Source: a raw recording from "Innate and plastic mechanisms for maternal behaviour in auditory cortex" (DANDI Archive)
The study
The authors image excitatory or inhibitory neurons in the auditory cortex of female mice while playing pure tones, pup distress calls, or calls morphed to be faster or slower. They ask how much of the cortex's sensitivity to pup calls is innate, and how experience with pups and oxytocin shape it. Virgins co-housed with a mother and litter were tested for pup retrieval every 12 hours and imaged at baseline, at first retrieval and 24 h later.

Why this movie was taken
It is one of many recordings made to compare sound responses across these stages. Mouse NV28 (C57BL/6), a co-housed virgin, is imaged in vivo 24 h after first retrieving pups, during pure tones in half-octave steps. Two-photon imaging; the single grey panel shows a calcium indicator (type not recorded) in inhibitory neurons, brighter as calcium rises with firing. Excerpt of raw frames 785-1018 of 1450, 3.9 frames per second, 0 to 59.14 s; running mean of 3 frames (0.8 s), light smoothing, fixed contrast. No motion or bleaching correction, so movement or focus shifts can also change brightness. Tone times and scale are not recorded; orientation may be rotated or mirrored.

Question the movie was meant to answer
Do inhibitory neurons change their calcium signal while tones are played, and if so, which ones and when?

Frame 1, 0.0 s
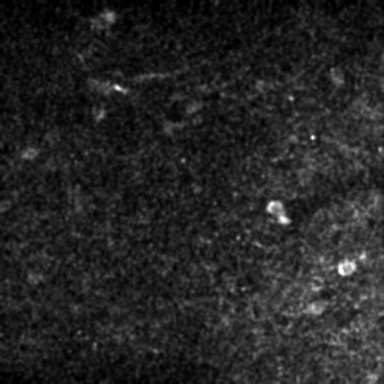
The inhibitory neurons of this auditory cortex are a sparse minority scattered among unlabelled excitatory cells, and they release GABA to set when, and how strongly, those cells answer sound. In other work, tones reach them through thalamic and local excitatory input. Spiking then opens voltage-gated calcium channels, and the indicator brightens within a fraction of a second and fades more slowly, so a brief response should appear as a quick rise and slower decay. The recording asks which of these cells respond to tones in a virgin that began retrieving pups a day earlier; any effect of that experience needs the other stages for comparison.

At this moment a few neurons stand out from a dim population. Two somata show bright cytoplasmic rings around darker centres, as expected if the indicator is largely kept out of the nucleus. One abuts a compact bright body, perhaps a second cell or a thick proximal dendrite. A fainter soma lies near the other, in a mesh of neuropil, probably dendrites and axons, that is brighter than elsewhere. Far from them, a short bright segment and a thin fibre look like neurites. One frame cannot separate high calcium from strong indicator expression, so these cells are not yet shown to be active.

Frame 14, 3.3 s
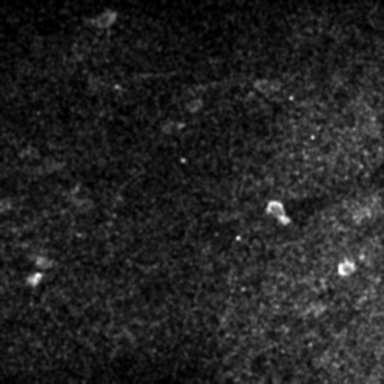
Two neighbouring inhibitory neurons, far across the field from the bright ring-shaped somata, appear to be building up calcium. Only a faint patch marked them at first. Both become distinct by about 1.5 s, and the more compact one keeps brightening to 3.3 s while its neighbour stays dimmer. A climb over roughly 2 s is slower than one brief burst should give, so repeated or sustained firing is more likely, perhaps from shared input. No tone time is known to tie it to.

Elsewhere the short bright neurite dims sharply within the first 1.5 s, and the faint soma near a ring cell sinks toward its neuropil, as if calcium were being cleared after earlier activity. However, other dim somata fade, appear or change outline over the same seconds, so a small shift in depth could contribute to both the rises and the falls. The two ring-shaped cells stay about equally bright, suggesting steady calcium or strong baseline indicator rather than a new response.

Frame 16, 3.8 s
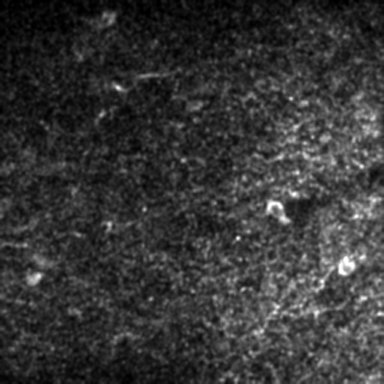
The inhibitory neurons' dendrites and axons most likely take up calcium together here, with a small change of depth alongside. The neuropil starts to lift at 3.3 s and roughly doubles by 3.8 s, not only around the two ring-shaped cells but, more weakly, across the far side of the field. One ring cell now shows a thin process running away from its soma into a beaded mesh, probably a dendrite or axon. Shared synaptic input, from a tone or from arousal, could raise calcium in many processes at once.

A shift in depth should dim some neurites as it brightens others, yet almost the whole field gains signal, the cells do not move sideways, and both ring somata keep their brightness above their surroundings. The short distant neurite brightens in step with the mesh, so its earlier fall could have been calcium clearing after all.

Still, the ring cell with the attached body loses part of its outline, and the compact neuron of the distant pair dims slightly as its shape changes, so the plane has probably moved a little, perhaps because the mouse moved.

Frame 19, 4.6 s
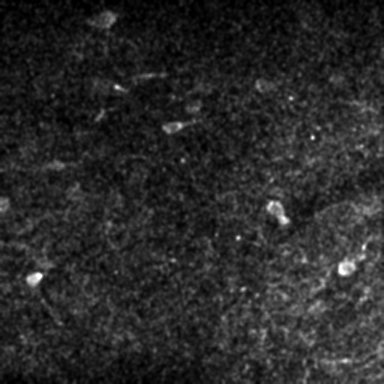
The surge in the dendrites and axons is clearing while the plane of tissue also changes a little, so two processes overlap. The neuropil tops out between 3.8 and 4.1 s and by 4.6 s has lost about two thirds of its rise, dimming across the whole field. A quick climb followed by a longer fall is what brief calcium entry should give, so I still favour shared input to many neurites.

Depth explains other changes better. A tapered inhibitory neuron with one process, barely visible at 3.8 s, emerges by 4.4 s and is sharp at 4.6 s, while other faint somata appear far from it. One ring cell loses its long beaded process on one side as another sharpens on the opposite side; calcium clearance could dim a neurite but would not swap it for another. The tapered neuron could also be responding to the same input, slightly later than the neuropil.

The compact neuron of the distant pair rebrightens strongly, with a thin process nearby. Both ring cells stay bright throughout, with no clear transient.

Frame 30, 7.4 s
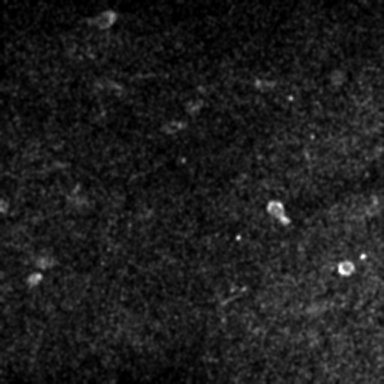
The dendrites and axons finish clearing, and the compact neuron of the distant pair goes through the largest somatic rise and fall so far. The neuropil loses most of its remaining signal by 5.6 s and flattens by about 6.5 s, the tail expected as calcium is pumped out after a shared rise. The tapered neuron loses its process and returns to its former dimness by about 5.4 s, which a short response or defocus could produce.

The compact neuron keeps brightening to 5.1 s, about a second after the neuropil peak, holds a lower level to about 6.7 s, then drops to less than half its peak by 7.4 s. Firing that outlasts the shared input would fit. But its process disappears, and its neighbour stays up and then fades with it after 6.9 s, so slow drift in depth could contribute.

Drift is clearer elsewhere: short fibres, probably neurites, emerge by 6.9 s, and one ring cell's beaded process shrinks to a bright spot as its soma becomes a cleaner ring. Both ring cells persist without a clear transient.

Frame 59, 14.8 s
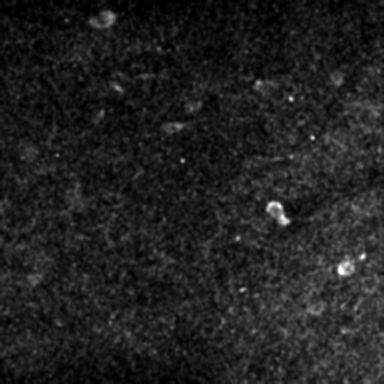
The dendrites and axons show another shared rise near the end of this interval, smaller than the first. The neuropil lifts from about 13.3 s, gains close to half its resting signal around the ring cells and about a third far away by 14.1-14.3 s, and is falling again at 14.8 s. A faint bump at about 9.2 s, clearer away from the ring cells, may be a weaker event of the same kind. Shared input could produce both; fibres sharpen near the ring cells at the later one, so some shift in depth may accompany it.

The compact neuron of the distant pair gives up most of its signal, either by clearing calcium after earlier firing or by slipping out of the plane. It fades from 7.4 s to almost nothing by 11.3 s, then returns only faintly. Its neighbour and the short fibres vanish by 8.7 s, which makes a depth change at least part of the cause.

The two ring cells keep most of their brightness, with no clear rise and decay. One fills in at 11.3 s, reopens, and is brighter on one side by 14.8 s, as different levels through soma and nucleus would look.

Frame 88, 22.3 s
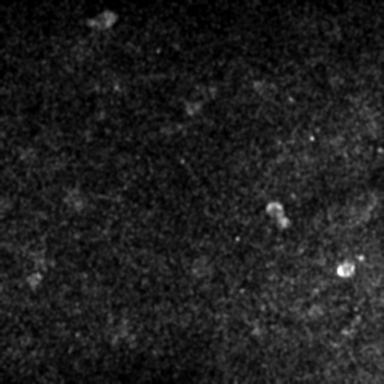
The dendrites and axons rise together again while the somata give no clear response. The neuropil climbs from about 18.9 s, peaks at 19.7 s and is back to rest by about 20.7 s, brief enough for calcium to enter many neurites on shared input and then clear. It follows the 14.1 s rise by about 5.5 s, and that one came about 10 s after the first surge, so the input may arrive at regular intervals of roughly 5 s, as repeated tones would. Isolated bright spots, probably neurites cut end-on, appear with it and the body attached to one ring cell dims, so a small movement probably goes along.

A separate change of depth comes at 22.0-22.3 s. That body and its ring soma dim and blur, the dark space beside them nearly closes, the tapered neuron fades and diffuse somata emerge elsewhere. These opposite changes point to another level of tissue, and the neuropil stays at its resting level through them. Moving through depth therefore does not by itself produce a surge. The other ring cell stays bright, without a clear transient.

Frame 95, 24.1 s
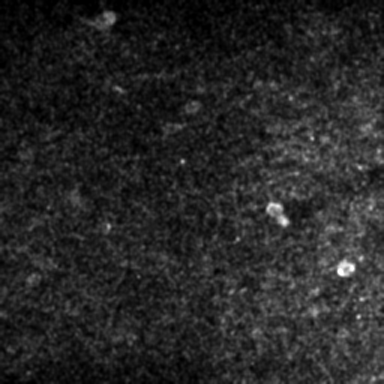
The neuropil around the two ring cells is probably taking up calcium again. Most of its brightening comes after 23.8 s and continues to 24.1 s, spreading through a mesh of fine processes, while the ring somata and the dark space beside one of them stay much the same. It begins about 5 s after the last surge began, which fits a regularly repeated input such as tones; arousal alone would not be expected to keep that spacing. Several neurites seen as bright points dim as others appear, so a small movement may accompany it.

The earlier part is a depth change. By 22.8 s the attached body regains its brightness and sharper edge as the dark space reopens, which makes calcium clearance an unlikely cause of its dimming at 22.3 s. The neuropil barely changed during that shift, so depth alone is a poor explanation for the later brightening. By 23.6 s two faint somata between the ring cells and the distant neurons resolve into small dim rings, without a flash. No soma gives a clear rise and decay.

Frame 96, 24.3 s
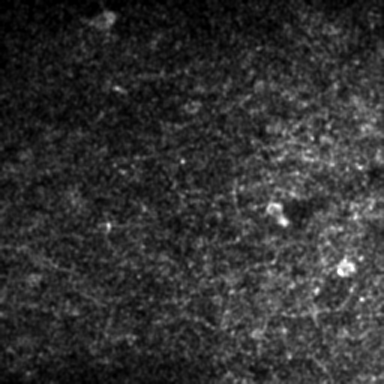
The inhibitory neurons' dendrites and axons brighten further, making this the strongest candidate so far for a shared rise in calcium. Within a quarter of a second the neuropil gains signal around both ring cells and, more weakly, far across the field. Fine processes stand out: a thin fibre beside the ring cell with the attached body was already faintly present, while a branching process near the other ring cell grows from little more than a blurred spot. Tone-driven or arousal-related input could load many neurites together, and the 0.8 s averaging would make a sudden onset look gradual.

The somata do not clearly join in. The ring cell with the attached body changes little and the tapered neuron dims slightly, while the other ring cell's dark centre partly fills as a short projection appears on its edge. A small faint ring between the ring cells and the distant neurons also loses definition. These mixed changes suggest that depth still contributes, perhaps through movement accompanying arousal.

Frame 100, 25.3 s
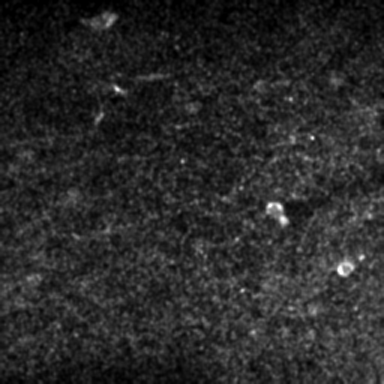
The shared rise in the dendrites and axons peaks and clears, with the shape of a brief calcium response. The neuropil tops out at 24.6 s, is still high at 24.8 s, falls to half about half a second after the peak, and at 25.3 s keeps roughly a third of its rise. The whole climb took under a second, so the fall is slower than the rise even after the averaging, as an indicator should behave when calcium is pumped out. This strengthens my reading of a shared input.

The anatomy shows some movement as well. The ring cell with the attached body dims as the surge peaks and recovers by 25.3 s. The other ring cell loses its branching process, and its soma changes from a partly filled body to a clean ring with a dark nucleus. The dark space extends into a longer band, probably a vessel. Far away, two short neurites sharpen by 24.6 s, though these could be brightening with the rest of the neuropil. Movement evoked by the same input could explain the refocusing; no soma shows a clear transient.

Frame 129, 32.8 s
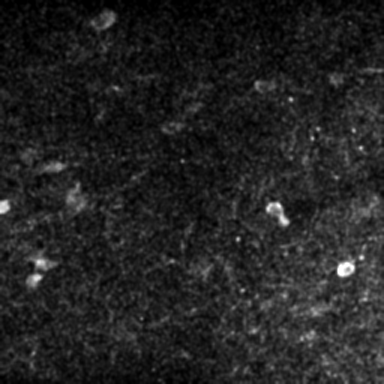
One inhibitory neuron gives the first convincing somatic calcium rise: the ring cell without the attached body. Its soma still shows a dark centre at 30.7 s, begins to fill at about 31.0 s, is bright throughout at 31.5-32.0 s, and by 32.8 s has dimmed enough for the nucleus to show. A burst of spikes opening calcium channels, then clearance, would fit, since the other ring cell, its attached body and the bright spot beside the active cell change little. My view of this soma as merely steady needs revising.

The neuropil has its own rise before this, peaking at 29.7 s, about 5 s after the 24.6 s surge. It slightly brightens the area over the active soma, but the soma's burst starts only after that rise has largely faded, with a smaller neuropil bump at 31.2-31.5 s. A regular input probably drives the neuropil; whether it also drives this cell is unclear.

One of the small somata between the ring cells and the distant neurons brightens at 30.0-30.7 s and fades by 31.5 s. By 32.8 s the distant pair, an elongated soma and especially a cell at the field's edge brighten. These may be firing, but outlines also sharpen, so depth could contribute.

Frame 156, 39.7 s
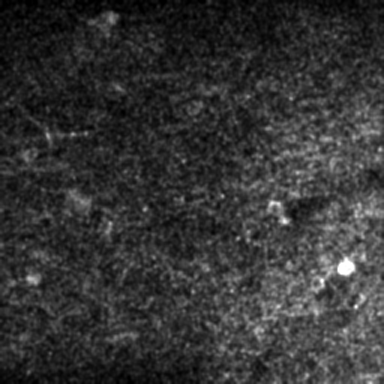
The ring cell without the attached body fires again, giving its second somatic calcium rise, at least as strong as the first. Its signal falls from 32.8 s to a low at 37.4-37.6 s, then from 37.9 s jumps to a bright, filled soma by 38.4-38.7 s and remains high at 39.7 s. At the jump the other ring cell and the neuropil change little, so a burst of spikes is more likely than a field-wide shift. Depth may contribute to the preceding low, when the soma looks blurred and its neighbouring bright spot is lost.

A large change of depth follows. The other ring cell fades from 38.7 s and almost vanishes at 39.2 s, while the active soma stays bright and the neuropil does not rise. Only then does the neuropil surge, strong by 39.7 s, as that ring cell is already returning. Movement and surge are therefore separable, and the surge is about 10 s after the one at 29.7 s, two steps of the earlier spacing, so shared input such as a tone is likely. The active soma fired before it, so the burst was not driven by that input. The distant pair, elongated soma and edge cell fade by about 36 s, through clearance or defocus.

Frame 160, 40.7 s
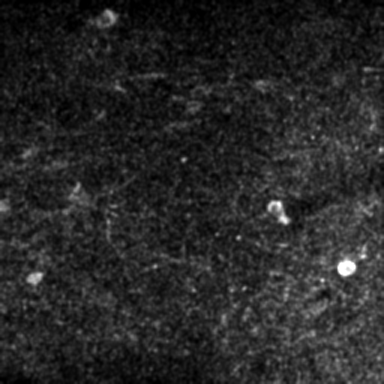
The ring cell without the attached body holds its calcium high while its surroundings fade, which strengthens the case that this neuron really fired. Its soma stays bright enough to hide small changes at this contrast; only a slightly dimmer centre, probably nucleus, emerges after 40.2 s. Continued spiking or slow clearance from a large soma could sustain it.

The neuropil peaks at about 39.9 s and loses most of its rise by 40.7 s, a fall that brief shared input to thin neurites would give. The plane is also settling: the other ring cell, nearly lost at 39.2 s, goes on recovering through the neuropil peak and is a sharp ring again by 40.7 s, while the small ring beside the active cell, the fine process between them and the distant branching process disappear. Several distant somata, including the one at the field's edge, return. Because that ring cell was brightening before the neuropil peaked, its recovery does not simply mirror the fading, so I read the surge mainly as calcium with movement added. The active soma stays bright through both.

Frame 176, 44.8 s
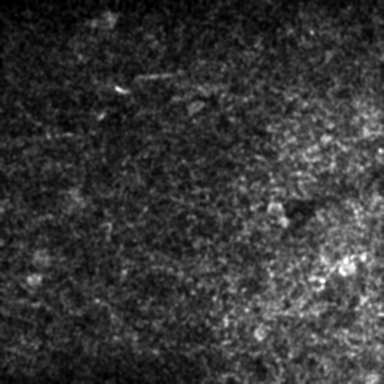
The ring cell without the attached body is clearing its calcium, completing the clearest somatic transient so far. It stays near its peak to about 41.5 s, a dark nucleus opens by 42.0 s, and most of the extra signal is gone by 42.8 s. The other ring cell holds nearly steady over that time, so slowing or ended firing followed by pumping and buffering of calcium explains the fall better than defocus. Several seconds near the peak suggest sustained spiking rather than one brief burst.

Between the ring cells, a curved neurite is bright from 41.5 to 42.8 s and gone by 43.5 s, and the neuropil around it has a modest rise at about 42.4 s, off the earlier spacing. Local calcium entry could light both, but neighbouring fibres come and go with it, so depth may contribute.

After 44.0 s the neuropil surges again, about 5 s after the last surge, which supports a regularly timed shared input, most simply the tones. The small ring beside the active cell returns and the other ring cell dims at the same time, so the tissue probably also moves. In other work, pure tones can trigger brief whisking movements in mice (PMC13326863), which would let one sound cause both.

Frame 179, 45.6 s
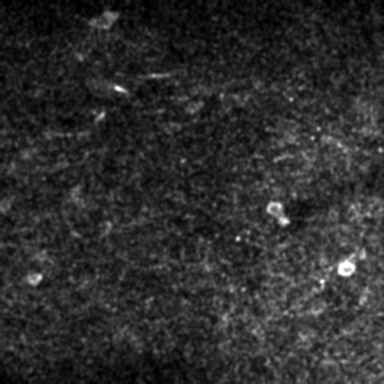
The dendrites and axons clear calcium after a surge that peaks at 45.1 s, about 5 s after the last peak. The neuropil stays bright to 45.1 s, then loses more than half its rise by 45.6 s, as thin neurites could after brief shared input, probably a tone. The plane returns over the same time: the small ring beside the active cell shrinks to a bright point, the process between them fades to a trace, and the other ring cell and its attached body regain their sharpness, as do the compact neuron of the distant pair and the soma at the field's edge. That ring cell dimmed as the surge began and was already recovering at its peak, so movement accompanies the surge but does not follow the same course.

The active ring cell changes from an irregular, filled body to a clean ring with a dark nucleus and a very bright rim, peaking about half a second after the neuropil. That delay would suit a small somatic response to the same input, and refocusing through the soma's middle would also concentrate its signal there, so I would not count this as another clear transient.

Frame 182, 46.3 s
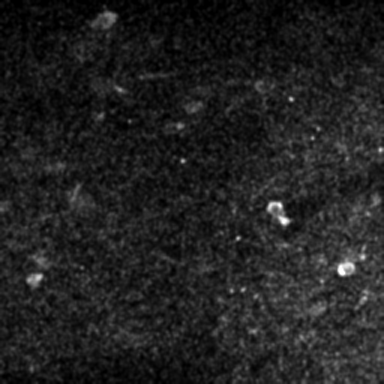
The dendrites and axons finish clearing the calcium of the last surge, and the tissue settles with them. The neuropil fades steadily from 45.6 to 46.3 s around both ring cells and across the field, and reaches its resting level by the end. The anatomy still exchanges a little: the bright point left from the small ring nearly vanishes and two short distant neurites dim, one of which has followed the large neuropil surges and may simply be clearing too. Meanwhile the soma at the field's edge becomes a clearer ring, faint somata emerge, and the other ring cell and its attached body stay sharp.

The active ring cell loses brightness mainly on one side of its rim by 46.3 s. Falling calcium should dim the cytoplasm more evenly, so a different level through soma and nucleus explains the lopsidedness better, though some clearance may be running underneath. This supports leaving its bright rim at 45.6 s uncounted as a clear transient. No other soma shows a convincing rise.

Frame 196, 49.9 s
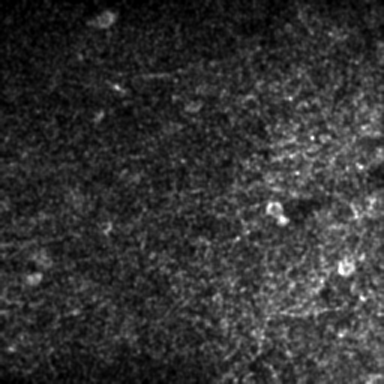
The dendrites and axons take up calcium together once more, on the same regular beat. The neuropil begins to lift by 49.4 s and surges by 49.9 s, about 5 s after the last surge, mainly around the two ring cells, where branching processes and a long thin fibre appear. Unlike at 39.7 and 44.8 s, the ring cell with the attached body keeps its outline and most of its brightness, so depth explains little of this rise. Spontaneous movement or arousal would not keep such even timing; repeated tones would. A bright point among the distant cells nearly vanishes and the compact neuron of the distant pair dims as new fibres appear, so a small movement may still accompany it.

A separate depth change came earlier: that ring cell and its body dimmed and blurred together at 47.6-48.1 s while a distant soma emerged, then recovered by 48.6 s as it faded. The neuropil did not rise then, which again separates movement from the surges. The previously active ring cell briefly filled and reopened, and now has a ragged rim, with no convincing new somatic transient.

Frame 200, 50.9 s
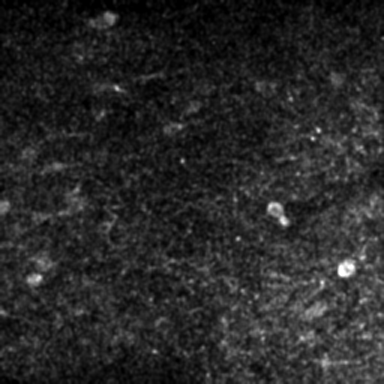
The dendrites and axons clear their calcium after the surge, which again looks like a shared response rather than a change of depth. The neuropil peaks at about 50.2 s, loses half its rise by 50.7 s and then falls more slowly, with about a third left at 50.9 s; the branching process and long thin fibre near the ring cells fade with it. The ring cell with the attached body stays sharp throughout. The field-edge soma and several diffuse distant somata emerge by 50.7 s, the compact neuron of the distant pair brightens and the vessel-like dark space stretches into a band as at 25.3 s, so the tissue has probably also moved slightly, or some of those somata are answering the same input late.

The previously active ring cell gains brightness as its ragged rim becomes a smoother, thicker soma around a small dark nucleus, highest at 50.9 s, about 0.7 s after the neuropil peak. The other ring cell shows no matching rise. A similar delayed brightening followed the 45.1 s surge, so a weak somatic response is possible; refocusing is too, and neither brightening matched its two large bursts.

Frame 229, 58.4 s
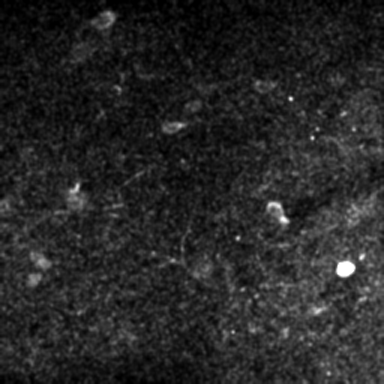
The ring cell without the attached body fires again, giving its third convincing somatic calcium rise. Its rim dims after 50.9 s to rest by about 52.5 s, brightens modestly to a peak at 55.6 s and returns to rest by 56.8 s. From 57.3 s the soma fills, reaching the display's ceiling by 57.9 s and hiding both the nucleus and the true peak. A burst of spikes driving calcium entry fits best, because the other ring cell keeps similar brightness and no neighbouring soma rises comparably.

The neuropil rests until about 55.0 s and shows only a weak rise near 55.6 s, when the 5 s beat would bring the next input; a tone that drives this patch poorly would do that. The soma's modest brightening falls on the same beat and could be a weak response. The large burst starts about 2 s later, with a second small neuropil rise to 58.4 s as a thin branching process appears far away. The three large bursts began at 31.0, 37.9 and 57.3 s, at different points between the regular neuropil inputs, so they look more like spontaneous or arousal-linked firing than fixed tone responses. Late or offset responses to particular tones remain possible.

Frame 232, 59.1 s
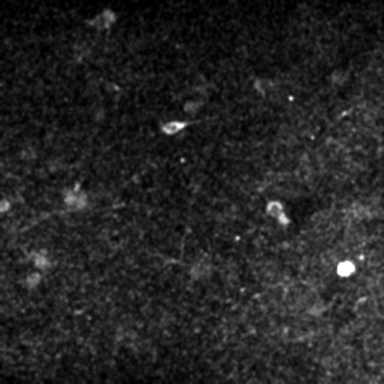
The ring cell without the attached body keeps its calcium high to the end of the excerpt, so its third transient is real but cut off before clearance. Its soma stays filled at the display ceiling from 58.4 to 59.1 s while the surrounding neuropil fades slightly, as at 40.7 s; continued spiking or slow somatic clearance could sustain it.

The tapered neuron brightens abruptly at 58.6 s and goes on rising to 59.1 s, with a bright rim around a small dark nucleus and a thin process. Its brightest parts end well above the level they reached when it sharpened at 4.6 s, and the other ring cell and the small soma beside it do not change in step, so it is probably firing. The field-edge soma returns, a distant ring blurs and the far branching process dims, so some refocusing may add to it.

Overall, one inhibitory neuron gives three convincing somatic calcium rises, whose timing is not fixed to the neuropil. The dendrites and axons as a population rise briefly about every 5 s, with movement sometimes added, which is what repeated tones would drive. Stimulus times are needed to name the tones.

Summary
Inhibitory neurons release GABA to shape when and how strongly excitatory cortical cells answer sound. When they spike, calcium enters and the indicator brightens, then dims as calcium is pumped out and buffered. Two kinds of signal appear here. First, their dendrites and axons brighten together on a regular beat of about 5.1 s: strongly near 4.0, 24.6, 39.9, 45.1 and 50.2 s, more weakly near 14.2, 19.7 and 29.7 s, barely near 9.2 and 55.6 s, and not visibly near 35 s. The strong surges roughly double the neuropil signal across the field, climb in under a second and fall more slowly. Second, one soma, the ring cell without the attached body, has three large calcium rises. It filled from 31.0 s and was bright at 31.5-32.0 s. It jumped from 37.9 s, stayed near its peak to about 41.5 s and cleared by about 42.8 s. It rose again from 57.3 s and was at the display ceiling to the end. Tissue also moves through focus, which explains many somata and fibres that appear or vanish.

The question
The movie answers this partly. Inhibitory neurons do change their calcium signal, and the best evidence for a response to tones is in their neuropil. Its surges keep a 5.1 s period, and the same period appears in another tone recording of this mouse and in tone recordings of two other mice, but not clearly in a pup-call recording of one of those mice, so the timing is probably set by the tones. Depth does not explain them well: at 22.3, 39.2 and 47.9 s the ring cell with the attached body dimmed or nearly vanished while the neuropil stayed level. Movement does accompany some surges, and in other work pure tones evoke brief whisking movements (PMC13326863), so a share of movement or arousal in the signal cannot be excluded.

Of the somata, only the ring cell without the attached body changes convincingly and repeatedly. It is an outlined ring at 0.0 and 14.8 s, brighter at 32.8 s while already falling, and filled at 59.1 s, while the ring cell with the attached body shows no comparable rise. Its large bursts begin at different points of the 5.1 s cycle, one of them before a surge, so they do not look like fixed tone responses. Smaller brightenings at 45.6, 50.9 and 55.6 s come near surges and may be weak responses or refocusing. The tapered neuron at 59.1 s is a probable second active cell. Tone times are missing, so no frequency can be assigned.

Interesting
1. The neuropil surges differ greatly in size from one beat to the next. Different tones could recruit different amounts of input to this patch of cortex, which would make the neuropil frequency-tuned as a population. I am confident in the timing and less so in the tuning. The tone log would test it by sorting surge size by frequency.

2. The active neuron's calcium stays high for seconds, and its bursts are not fixed to the beat. It may follow arousal or spontaneous network events, since modest neuropil rises off the beat come with the first and third bursts; late responses to preferred tones are also possible. My confidence is moderate for three bursts. Face or body video, tone times and unclipped traces would separate these.

3. The tapered neuron brightens sharply in the last half second, beyond its level when it sharpened at 4.6 s. It may be firing, with refocusing adding to it. The following raw frames and depth-matched image stacks could decide.

